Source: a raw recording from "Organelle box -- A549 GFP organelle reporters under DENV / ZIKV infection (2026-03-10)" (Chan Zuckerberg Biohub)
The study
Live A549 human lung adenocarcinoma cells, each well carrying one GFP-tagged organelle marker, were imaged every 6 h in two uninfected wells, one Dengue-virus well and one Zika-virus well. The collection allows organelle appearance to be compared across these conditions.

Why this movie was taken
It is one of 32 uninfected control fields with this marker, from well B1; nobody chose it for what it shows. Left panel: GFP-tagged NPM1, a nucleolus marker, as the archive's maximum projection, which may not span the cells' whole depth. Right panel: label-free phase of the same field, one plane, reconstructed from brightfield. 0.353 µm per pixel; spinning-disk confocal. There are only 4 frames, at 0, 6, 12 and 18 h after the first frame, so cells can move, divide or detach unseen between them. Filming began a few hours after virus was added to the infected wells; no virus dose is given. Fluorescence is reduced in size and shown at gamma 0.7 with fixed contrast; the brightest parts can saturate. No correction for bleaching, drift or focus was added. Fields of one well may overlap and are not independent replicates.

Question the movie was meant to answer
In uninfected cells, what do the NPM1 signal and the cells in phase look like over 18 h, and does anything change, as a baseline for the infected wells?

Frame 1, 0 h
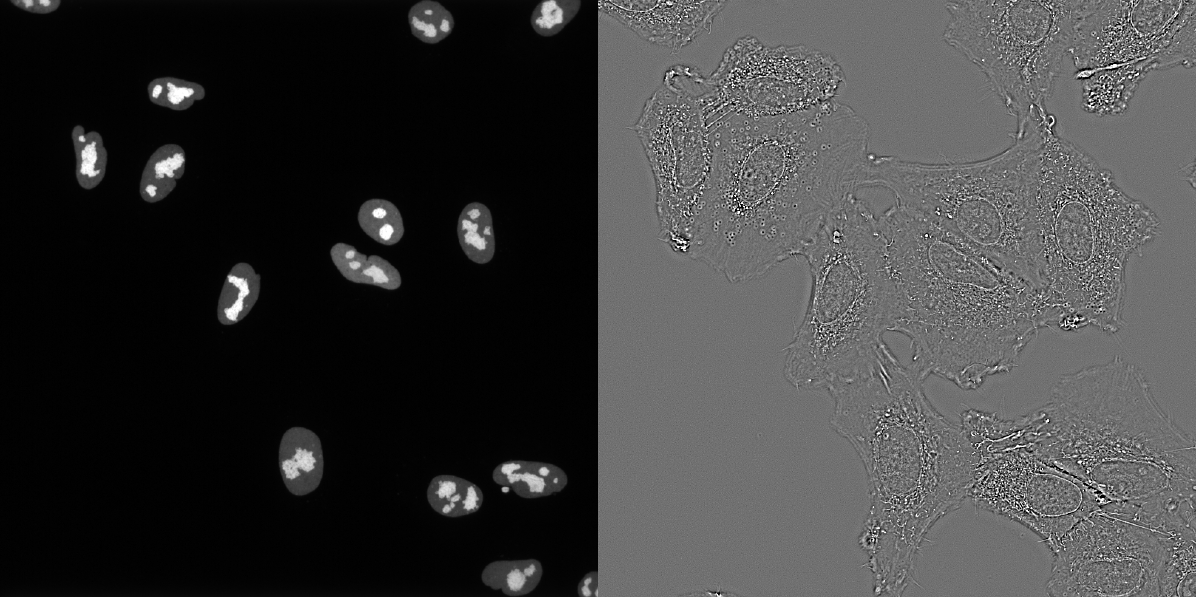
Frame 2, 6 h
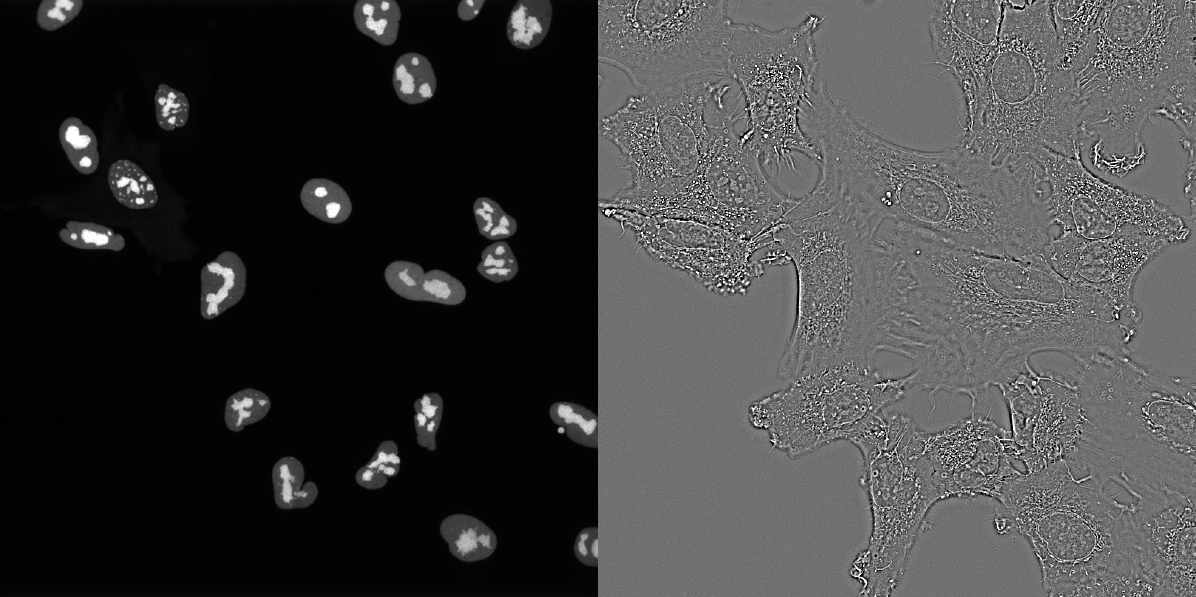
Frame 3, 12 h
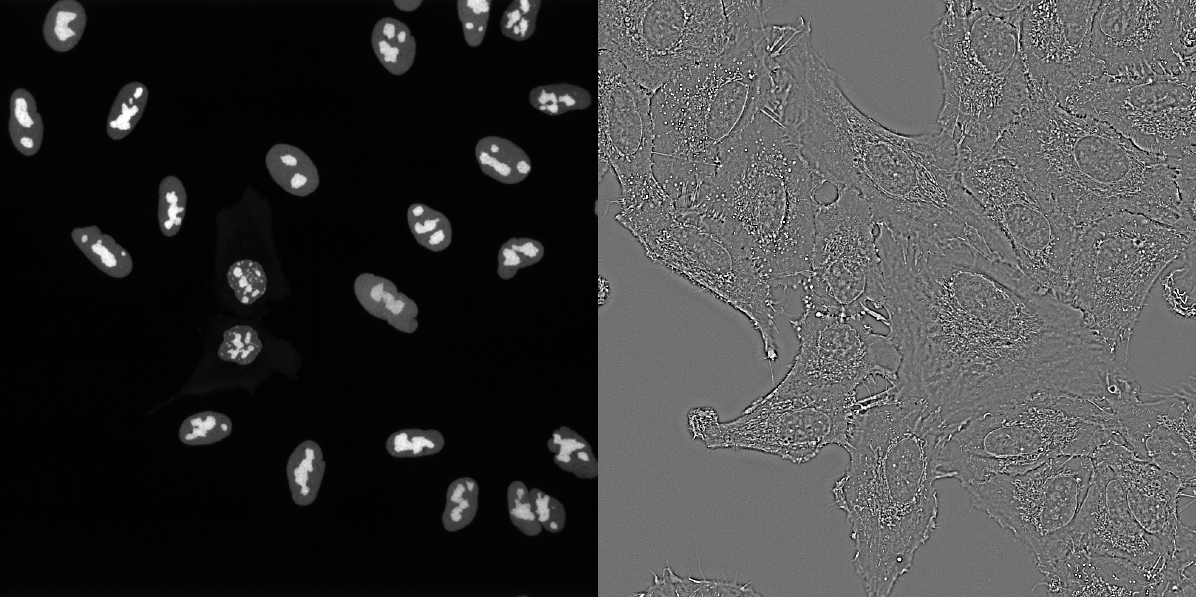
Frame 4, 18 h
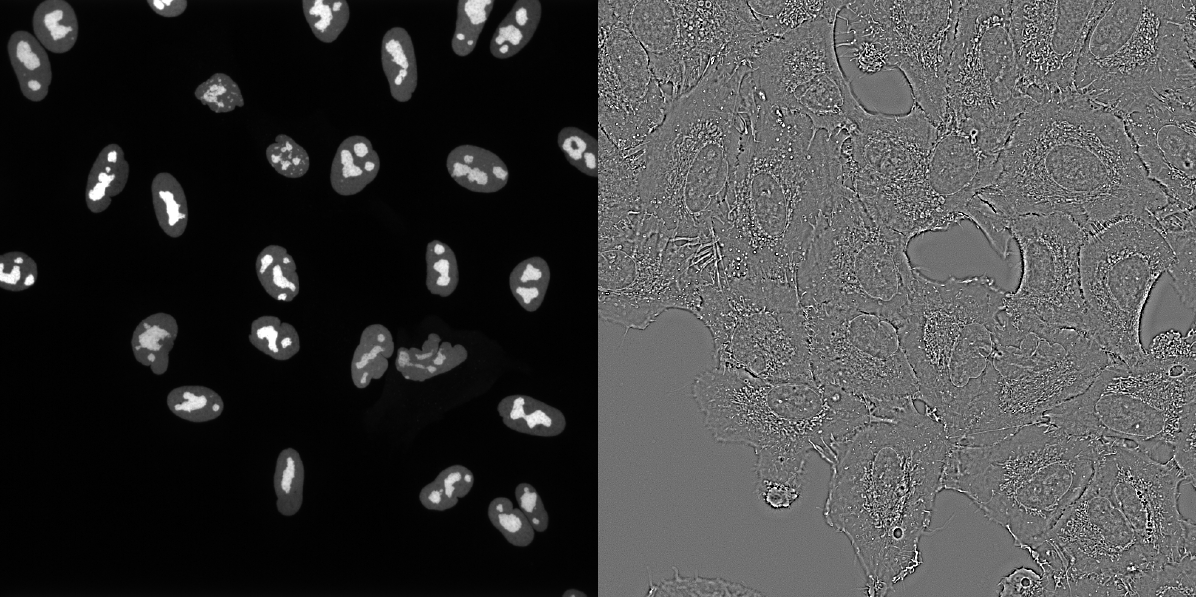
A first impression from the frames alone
An apparently enlarged, bilobed parent gives two unequal daughters, one deeply lobed with thin nucleoli and cytoplasmic NPM1. Frames: the bilobed nucleus present from 0 to 12 h is gone at 18 h. Two large nuclei lie nearby. One is fairly compact. The other has several deep lobes, thin broken nucleoli, a diffuse brighter patch at the end facing its partner, and faint NPM1 signal through the surrounding cytoplasm. Knowledge: the envelope should reseal and NPM1 should be re-imported on a similar schedule in both sisters, while lobed nuclei often follow chromosome missegregation or uneven envelope assembly. Inference: a polyploid parent divided and one daughter reassembled badly or leaks. Because the cytoplasmic signal is so unequal, the cytoplasms are probably already separated, which argues against a simple binucleate cell, although partial mixing is possible.

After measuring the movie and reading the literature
One of two neighbouring nuclei is lobed, leaky-looking
In one uninfected field, two neighbouring nuclei that may be sisters differ: one is deeply lobed and its cytoplasm alone still holds some nucleolar protein, but the division was not seen, happened once, and similar lags or lobes occur separately in other new cells of the same well.

After mitosis human cells rebuild the nuclear envelope and re-import nuclear proteins, including the nucleolar protein NPM1 (established knowledge). Did one cell here make a misshapen daughter that lagged behind its sister? The decisive tests (seeing the division, DNA content, lamina, later clearance) cannot be run on four frames.

Seen. A single notched nucleus with pale nucleoli is present from 0 to 12 h. At 18 h two adjacent nuclei lie near its last position. One is fairly compact; the other has several deep lobes, also visible in single-plane phase, so the projection did not create them. Cytoplasmic NPM1 is 6.7 around the lobed nucleus and 1.2 around its neighbour, against a field median of 1.1; it is the only one of 20 non-edge objects above 3. The signal stops between the nuclei, which argues against one binucleate cell.

Inferred. The two are probably sisters (about 70%). Of 26 segmented objects at 18 h, these two alone have the parent's low nucleolar contrast. However, the compact nucleus matches the parent so closely in contrast, nucleoplasmic level and notch that it may be the undivided parent (about 25%), and linkage without a division term joins those two. Newly formed nuclei also tend to lower contrast, so the lobed nucleus's value is weaker evidence than it looks.

Against the strong reading. The parent is not clearly enlarged: other nuclei are as large and hold as much projected NPM1. The two nuclei are near equal in area and sum; only their summed area, larger than in 4 other presumed new pairs of this movie, hints at extra DNA. Of 8 other presumed pairs measured, 1 is clearly one-sided, with ordinary nuclei (9.5 vs 3.1); only 3 of the 8 are at a comparable stage, so asynchrony without lobing is not rare enough to exclude. In another field of this well, two lobed nuclei both have raised cytoplasm, 6.1 and 3.8. Low-solidity objects with baseline cytoplasm occur in the infected movies. The full combination was seen in 0 of 5 other movies.

Mechanism: untested. Poor reassembly, leak and plain asynchrony remain open. The nearest opened paper, PMC12669695, shows that one spindle pole can misshape one nascent nucleus after perturbation; PMC13761373 states that lobulations are not associated with rupture. The record has no paper and mentions none of this. What remains is one spontaneous co-occurrence, useful mainly as a warning that lobed nuclei and faint cytoplasmic NPM1 occur in uninfected cells.

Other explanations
1. The compact nucleus is the undivided parent and the lobed cell has another origin (about 25%). For: nucleoplasm 0.176 vs 0.180, contrast 3.01 vs 3.03, notch, nearest-neighbour link. Against: area and sum fall by 17% and 21%; no low-contrast source for the lobed cell and no second raised cytoplasm in the field.
2. Interphase rupture or leak in a lobed cell, no recent division (about 15%, overlaps with 1). For: lobed; nucleoplasm 17% below its neighbour. Against: 0.147 is ordinary for the field, the neighbour is the outlier; PMC13761373 states that repair usually takes 10 to 15 min and that lobulations are not associated with rupture.
3. Ordinary asynchronous clearance, with coincidental lobing (about 40% within the sister reading). For: 1 of 3 comparable late pairs is one-sided with ordinary nuclei; low-solidity objects with baseline cytoplasm exist, for example 0.76 at 0.7 and 0.83 at 1.4 in DENV_2 and 0.80 at 0.9 in ZIKV_10 (some may be touching or fragmented nuclei), so lobing does not by itself bring signal. Against: the only lobed pair with raised cytoplasm in the other uninfected movies is also in this well.
4. One binucleate cell (under 5%): against, 6.7 vs 1.2 with an edge between the nuclei.
5. Projection, focus or display artefact: under 5% for shape and asymmetry. The single-plane phase shows the lobes. A projection that misses depth could alter sums and could dim a thin cytoplasm, but one cell at field baseline and its touching neighbour six-fold higher is hard to produce so. Gamma was undone before measuring; the 6 h sampling, not the projection, is the main limit.

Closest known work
Nearest opened: PMC12669695 (passages). Aurora A inhibition, or loss of one centrosome's Aurora A, lets NuMA bend the segregating chromosomes at one pole, giving asymmetric organisation of the nascent nuclei in HeLa. Same: one abnormal nascent nucleus is possible. Differs: perturbed cells; no NPM1 clearance in the passages read. Left as new here: only a spontaneous, one-off co-occurrence of lobing and one-sided cytoplasmic NPM1 in A549.
PMC13761373 (passages): in mouse fibroblasts blebs typically form within 12 h after mitosis and lead to ruptures; lobulations are said not to be associated with rupture, which counts against the leak reading. Differs: cell type, blebs, no sister comparison in the passages read.
PMC12528419 (passages): chromatin bridges deform daughter nuclei (elongated). Differs: no leakage in the passages read.
PMC13672370 (one passage plus abstract): mitotic slippage gives deformed polyploid nuclei. Differs: no sister pair in what was read.
Not opened, abstracts only: PMC11379398 (reassembly defects in Drosophila); PMC11123513 (review of reassembly and rupture repair).

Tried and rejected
Tests the strong claim needs and that cannot be run: a view of the division (6 h spacing), DNA content, lamina or envelope integrity, and clearance over time (18 h is the last frame).
Drift by phase correlation: poor for phase images. Hungarian linkage: no division term, and links shift with weight, so a warning only. Low contrast as a fingerprint: works only inside this field; other fields hold many nuclei near 2.0 to 2.4, partly because the threshold there sits at 2x nucleoplasm. First ring measure (90th percentile) read 7.4 for the compact nucleus by picking up the neighbour's cytoplasm and was replaced by an outward-facing band. One pair (uninfected1_4, 18 h) failed on one side. Sisterhood of every comparison pair is presumed from proximity and nuclear texture.

